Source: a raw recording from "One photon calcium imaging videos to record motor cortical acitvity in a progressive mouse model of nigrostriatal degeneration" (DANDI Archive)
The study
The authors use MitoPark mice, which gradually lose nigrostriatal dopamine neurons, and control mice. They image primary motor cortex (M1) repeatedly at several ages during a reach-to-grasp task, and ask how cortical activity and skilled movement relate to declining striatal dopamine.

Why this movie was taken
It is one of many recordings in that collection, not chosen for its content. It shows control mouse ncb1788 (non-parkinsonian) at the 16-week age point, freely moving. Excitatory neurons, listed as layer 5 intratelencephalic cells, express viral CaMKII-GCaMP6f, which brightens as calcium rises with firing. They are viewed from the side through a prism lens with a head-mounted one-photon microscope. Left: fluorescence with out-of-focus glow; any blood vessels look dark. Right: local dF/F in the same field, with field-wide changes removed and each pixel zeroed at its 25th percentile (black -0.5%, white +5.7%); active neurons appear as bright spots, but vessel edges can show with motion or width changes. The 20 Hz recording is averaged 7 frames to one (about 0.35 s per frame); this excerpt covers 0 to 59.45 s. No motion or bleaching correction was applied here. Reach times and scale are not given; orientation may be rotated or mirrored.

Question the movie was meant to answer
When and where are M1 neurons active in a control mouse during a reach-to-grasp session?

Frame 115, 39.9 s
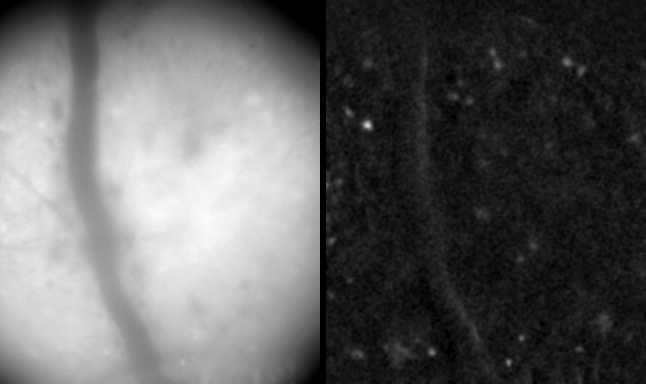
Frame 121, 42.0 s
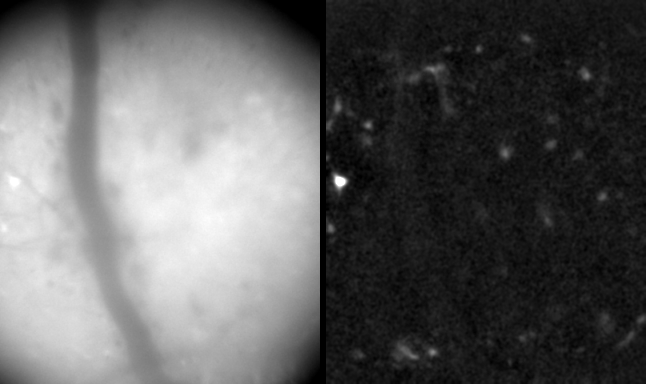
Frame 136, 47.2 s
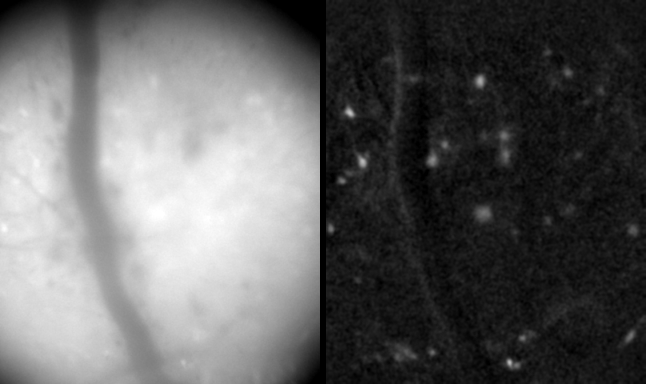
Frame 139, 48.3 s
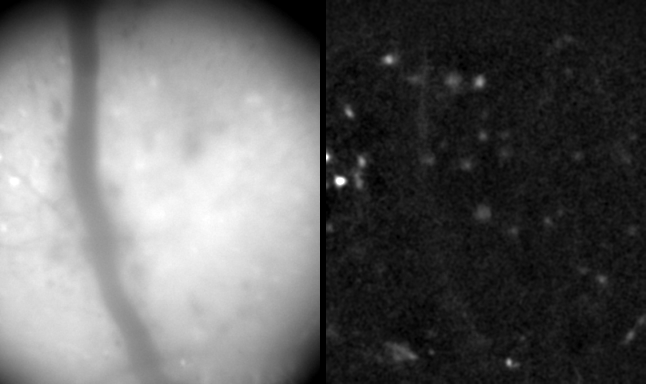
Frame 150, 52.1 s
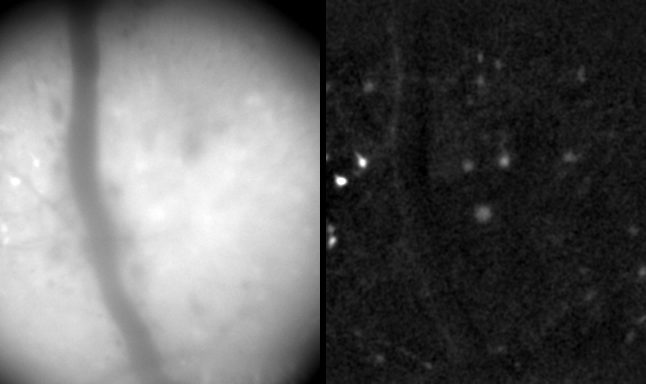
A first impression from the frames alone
Slow branched calcium signal reaches a vessel and lingers over it for several seconds. Seen: a forked signal appears at 40.9 s. The part beside the vessel brightens first and the segment over the vessel is still climbing at 42.0 s. The outer arm is lost by 44.8 s, but a fixed patch over the vessel remains at 45.8, 47.2 and 48.3 s and faintly at 49.0 to 50.7 s. It has no soma, outlasts most nearby neuronal events, and stays put while the vessel margins change. Known: astrocyte endfeet can show slow calcium signals that spread around vessels; dendrites in front of a vessel can also carry calcium. Inference: an astrocyte process or endfoot with leaked GCaMP is possible, as is a dendrite crossing in front of the vessel or a perivascular cell. The background lists only excitatory neurons, so either a labelling leak or an unusually prolonged local dendritic signal would need explaining.

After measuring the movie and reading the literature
Slow forked calcium signal crossing a brain vessel
In the motor cortex of one mouse, a thin forked structure lying across a large blood vessel lit up with calcium for about ten seconds, and the same shape lit up twice in a recording of that mouse labelled four weeks later, but whether it belongs to a neuron or an astrocyte cannot be told from these films.

The decisive test, cell identity, could not be run: there is no marker, no histology and no 20 Hz data here. What follows concerns a structure, not a cell type.

A forked calcium signal does appear over the large vessel of this control mouse, from frame 118 to about 146: a patch in front of the vessel, a thinner fork beside it and a faint arm. It keeps its form when the left panel is motion-corrected and dF/F rebuilt. The patch reaches +3.9% while identical boxes along the vessel stay below 0.64%. Display processing did not make it: the brightening is present in the left panel before any blur subtraction. Averaging seven frames can, however, hide fast structure and blur onset order below 0.35 s, and the excerpt cuts off the last 20-week event.

It comes back. In the same mouse's 20-week recording the shape appears twice at the aligned place, r=0.82 each, above every one of 150 other places (maxima 0.66 and 0.76) and above its mirror image. That is 3 events in 2 recordings of 1 mouse; no counterpart was seen by eye in four other mice.

'Reaches the vessel' is not supported. Fork and patch start within one to three frames, with the patch no later at threshold. The patch then climbs more slowly: half-rise is later than the fork's in 3 of 3 events, clearly so in 2 of 3. The fork goes dark first in 3 of 3. One caution: a round spot beside the fork flashes alone at frames 94-97 and 107-109 and may contaminate the fork trace in the main clip.

'Outlasts most neuronal events' holds: decay is slower than in 96% of 116 spots, but its half-width lies below the 95th percentile, so duration does not exclude a neuron.

Slow rise, vessel position and the lack of an agreed parent soma favour an astrocyte. Awake two-photon work shows slow, compartmental endfoot signals (PMC7758506). Against this, it is a narrow line across the vessel, it is long relative to somata, and one of three events rose in about 0.7 s. The patch is exactly as wide as a typical soma and twice as long, so it may itself be an elongated body or thick dendrite. AAV9-CaMKII labels interneurons (PMC10088982). I put neuron at about 0.55 and astrocyte at about 0.35; neither is shown.

The parts of the source preprint I read (PMC13252005) do not mention astrocytes or vasculature. What is left as new is small: one recurring, unidentified process-like signal that soma-based curation might discard (inference).

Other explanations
1) Astrocyte process or endfoot with leaked GCaMP (about 0.35). For: position on a large vessel, 3 s rise and roughly 10 s event, neighbouring compartments with different kinetics, no agreed soma. Against: a narrow line across the vessel, not a glow or a sheath along its wall; long reach; fast rise in 1 of 3 events. I found no paper documenting astrocyte leak for this vector; two searches (17, 27) do not rule it out.
2) Perivascular or mural cell, or OPC (about 0.07). For: position. Against: extension off the vessel and the listed vector. Not tested.
3) Motion, focus or vessel-width artefact (below 0.03). Against: stays after motion correction, fixed while vessel edges flip, matched boxes silent, same shape in another recording.
4) Overlap of separate cells (below 0.03 for patch plus fork; open for the outer parts). A round spot at about (107,71), beside the fork, flashed alone at frames 94-97 and 107-109 without the patch. It overlaps the fork box and could contribute to the fork trace, so the kinetic difference may be partly contamination in the main event; no such spot stood at the aligned place in the 20-week bursts viewed, where the order held. The spot near (146,86) tracks the patch in the main clip (r=0.76) but not at 20 weeks (r=-0.05), so it is probably separate.

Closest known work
Nearest opened: PMC7758506 (in part), two-photon endfoot calcium in awake mice. Same: slow signals at penetrating arterioles, local hot spots that spread, compartments behaving independently. Differs: barrel cortex, whisker-evoked, identified astrocytes, endfoot in cross-section. What is left as new here is only that one unidentified structure recurs across recordings in a CaMKII-GCaMP miniscope film.
PMC10088982 (opened in part): AAV5 and AAV9 CaMKII vectors label several interneuron types. Same promoter and serotype; histology and opsins, no GCaMP imaging.
PMC11002016 (opened in part): astrocyte calcium in freely moving mice by fibre bundle; astrocyte-specific labelling.
PMC10278990 (not opened, abstract): astrocyte signals start in distal processes and move to somata in locomotion.
PMC6974354 (not opened, abstract): layer 5 tuft signals widespread and coupled to soma.
PMC5524333 (opened): only reference-list text returned; not used.

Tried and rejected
- Artefact: matched boxes along the vessel, motion correction.
- Chance match between recordings: template over all time windows, 150 other places and a mirrored template; all lower than the true match.
- Parent soma: seed correlation; candidates (146,86), the 20-week cell at (62,101) and the fuzzy 20-week blob at (117,137) each fail in at least one event.
- Directional wave: 3-sd onsets within 1-3 frames and not ordered toward the vessel.
- Vessel dilation or motion as cause: width change about 1.5 sd; large motion steps (frames 25, 42-43, 59, 89, 101, 170) have no consistent following event.
- Smooth, non-spiking trace as a glial sign: frame-to-frame changes in the event (sd 0.31) exceed baseline (0.16), so it gave no support.
- Elongated-slow-event detector: found it at frame 121 but also many edge shapes, so not used for counting elsewhere.
- Could not be run: 20 Hz onset order, cell markers, histology, full session, reach times. The first phase-correlation script failed on a library argument.

